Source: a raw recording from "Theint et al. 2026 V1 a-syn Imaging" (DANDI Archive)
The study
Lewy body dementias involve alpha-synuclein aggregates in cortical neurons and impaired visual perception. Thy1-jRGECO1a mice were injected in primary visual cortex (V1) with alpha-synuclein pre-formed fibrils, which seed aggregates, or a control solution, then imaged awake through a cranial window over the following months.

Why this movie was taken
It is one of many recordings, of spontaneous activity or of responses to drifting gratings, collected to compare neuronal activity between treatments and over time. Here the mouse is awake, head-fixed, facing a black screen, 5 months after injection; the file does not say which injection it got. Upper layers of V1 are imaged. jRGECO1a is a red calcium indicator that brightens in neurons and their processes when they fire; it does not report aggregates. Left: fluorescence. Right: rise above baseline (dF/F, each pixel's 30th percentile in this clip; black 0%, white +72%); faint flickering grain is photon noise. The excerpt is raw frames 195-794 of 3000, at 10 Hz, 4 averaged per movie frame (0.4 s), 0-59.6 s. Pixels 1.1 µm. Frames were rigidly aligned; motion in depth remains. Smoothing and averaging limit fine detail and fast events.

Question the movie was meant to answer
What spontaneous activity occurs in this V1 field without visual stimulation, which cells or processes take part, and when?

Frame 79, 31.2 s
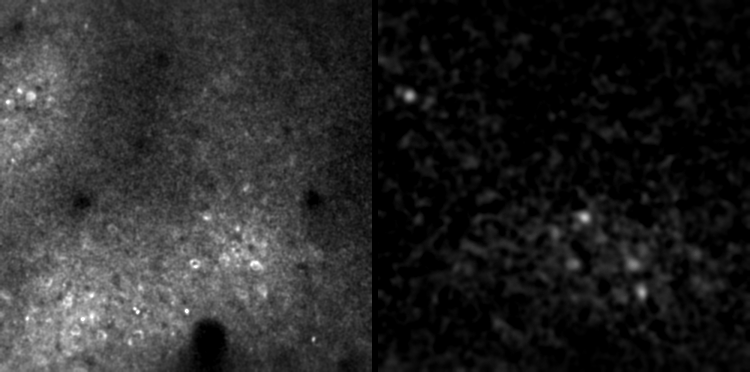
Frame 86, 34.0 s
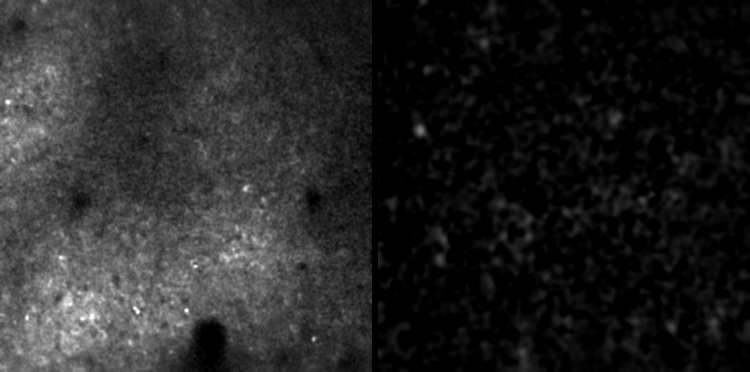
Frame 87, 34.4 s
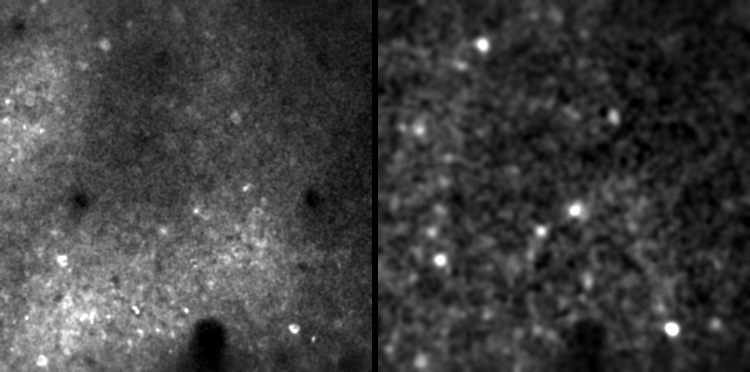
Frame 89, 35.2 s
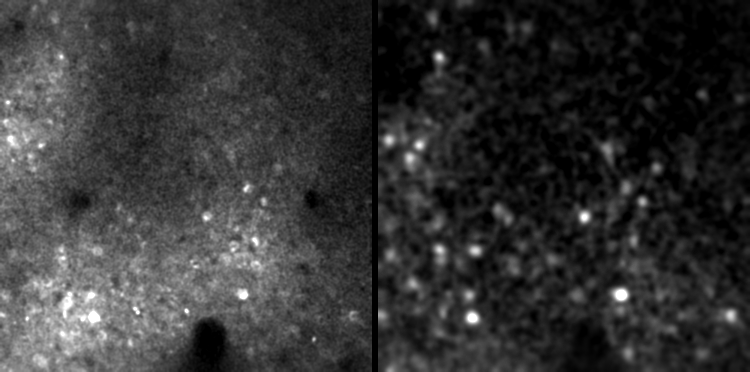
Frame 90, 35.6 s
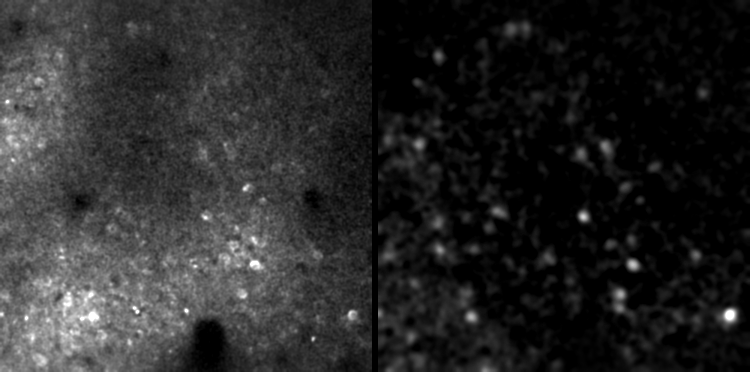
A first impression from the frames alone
The broadest recruitment unfolds as at least two successive sets of neurons at the start of a tissue movement. Seen: from near-silence at 34.0 s, widely separated cells reach or approach the top of the dF/F scale at 34.4 s. A different lower-patch cell and a cell nearer the large vessel dominate at 35.2 s, and a far-right cell and a central-patch cell dominate at 35.6 s. About 12-16 sites are up at the peak, against a usual three. Per the notes, the neuropil falls before cell outlines change most, so displacement alone does not explain the lift. Inference: a movement- or arousal-linked drive recruits the most excitable cells, with recurrent relay or staggered input bringing in later ones. Some late sites may be focus effects.

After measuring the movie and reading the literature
Brain cells fire in a staggered one-second burst
In one mouse facing a black screen, one widespread burst in visual cortex brought in 28 scattered cell activations over about a second rather than all at once; its cause, and whether the order is ever repeated, could not be determined.

First, what could not be tested: whether the order repeats (it needs many events in all 3000 raw frames), whether the mouse moved (no behaviour record, and alignment removed rigid shifts), and whether a true depth shift would reproduce the pattern (no z-stack). The cause is therefore open.

What is seen is one event. At 34.0 s visual cortex is almost quiet. One 0.4 s frame later neuropil rises 11-17% in 16 of 16 blocks and 11 cells switch on where three is usual; 8 and 9 more onsets follow, then background returns. The 28 onsets are the largest cluster in this clip and none of 1000 shuffles matched it. Cells are staggered: the frame-89 set is at baseline in frame 87 (mean Z -0.5), and 6 of 8 in the frame-88 set are too, while opening cells are already decaying. Averaging could split a synchronous event between two frames, not three. The claimed third set at 35.6 s is only background, with 3 onsets.

The link to tissue movement is not supported. Twenty-four specks keep size and place. They do dim by 9-10% in one frame, less than 1 px of blur gives, and other frames with such dimming have one or two onsets. A test based on cells falling below baseline had no power and is withdrawn.

The leading reading is a brief shared drive with cells firing at varying moments. Onsets follow neuropil elsewhere (r 0.46) and the sets are not spatially grouped. Against it, neuropil predicts only about 18 of the 28 onsets, missing most at frame 89, and pairs elsewhere lean forward (15 against 8; p 0.23 and 0.06), so relay remains possible. In gratings the pairs show no order (4 against 3). 'Most excitable first' is not supported: 6 of 11 opening sites fire only once, against 5 of 57 in other events, though 44 of 156 sites overall do so and the comparison is post hoc.

Clustered onsets reach p<0.05 in 4 of 5 other movies but survive correction in 2, one of them with gratings. The nearest opened paper reports spontaneous ensembles and roughly one-second sequences in awake V1; coherent neuropil is also known. What is left as new is one more example. The source paper could not be read.

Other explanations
1. Recurrent relay or true sequence (about 25%). For: late cells at baseline at first; excess onsets at frame 89 beyond the neuropil model; pairs elsewhere in the clip 15 forward, 8 backward, 6 same. Against: that excess is not significant (label permutation p 0.23; circular shift p 0.06); gratings 4, 3, 3. Underpowered: 6 of 11 first-set cells have no other onset.
2. Focus or movement makes the burst (about 6%; some individual late sites perhaps 10%). For: the 9-10% speck dip. Against: specks in place and nearly sharp; cells decay over frames; frames 40 and 78 with similar fitted dimming (0.89, 0.90) have 2 and 1 onsets; blurring a quiet frame by 1-3 px lit no more than 1 site. Blur is not a true depth shift, so new cells entering the plane were not simulated.
3. Gain step (<1%): specks minus surround unchanged (z -0.8 to 1.3); regions decay differently.
4. 'Most excitable cells first': not supported. 6 of 11 opening sites fire once only, against 5 of 57 distinct sites in ten other events (p 0.0013), but 44 of 156 sites overall fire once and sites were picked partly from this event; versus late cells p 0.09.
5. Alpha-synuclein effect: untestable, treatment unknown.

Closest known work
Nearest, PMC8376248 (opened, passages): awake mouse V1 layer 2/3, spontaneous ensembles, stable and transient, and seqNMF sequences within about 1 s windows persisting over days. Same: scattered cells coactive or successive in spontaneous V1 activity. Differs: GCaMP6, many events, blue screen. Left as new: only this one example in a jRGECO1a mouse, with neuropil lift.
PMC5519560 (opened, passages): V1 neuropil coherent over at least 200 um, cells more heterogeneous. Differs: gratings, no onset order.
PMC8643497 (opened, passages): fibril-seeded mice, S1, more spontaneous activity and more correlation during whisking, none when stationary. Differs: area and seeding; treatment here unknown.
PMC11785254 (opened, passages): fibril-injected sensorimotor cortex, altered coherence; loosely related.
PMC10238096, PMC5030095 (not opened, abstracts): arousal-tracking axons; locomotion-responsive V1 cells in darkness.

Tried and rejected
Below-baseline sites as a focus test: withdrawn, since blur of up to 3 px also gave 0 such sites. Structural correlation as a focus test: blur raised it. Spatial grouping (p 0.51). Fixed order (p 0.23 and 0.06; gratings). Neuropil alone as predictor: predicts about 18 of 28 onsets. Third set at frame 90. Gain step. Source paper unavailable.
Processing: averaging four raw frames could split one synchronous event across two adjacent frames but not delay cells that are at baseline in 87 and rise only in 89; smoothing cannot create single-cell rises in one frame. The 30th-percentile baseline sets only display level. Alignment removed rigid motion, so accompanying movement cannot be excluded. Only 600 of 3000 raw frames were seen, so 'broadest' holds for this clip alone.

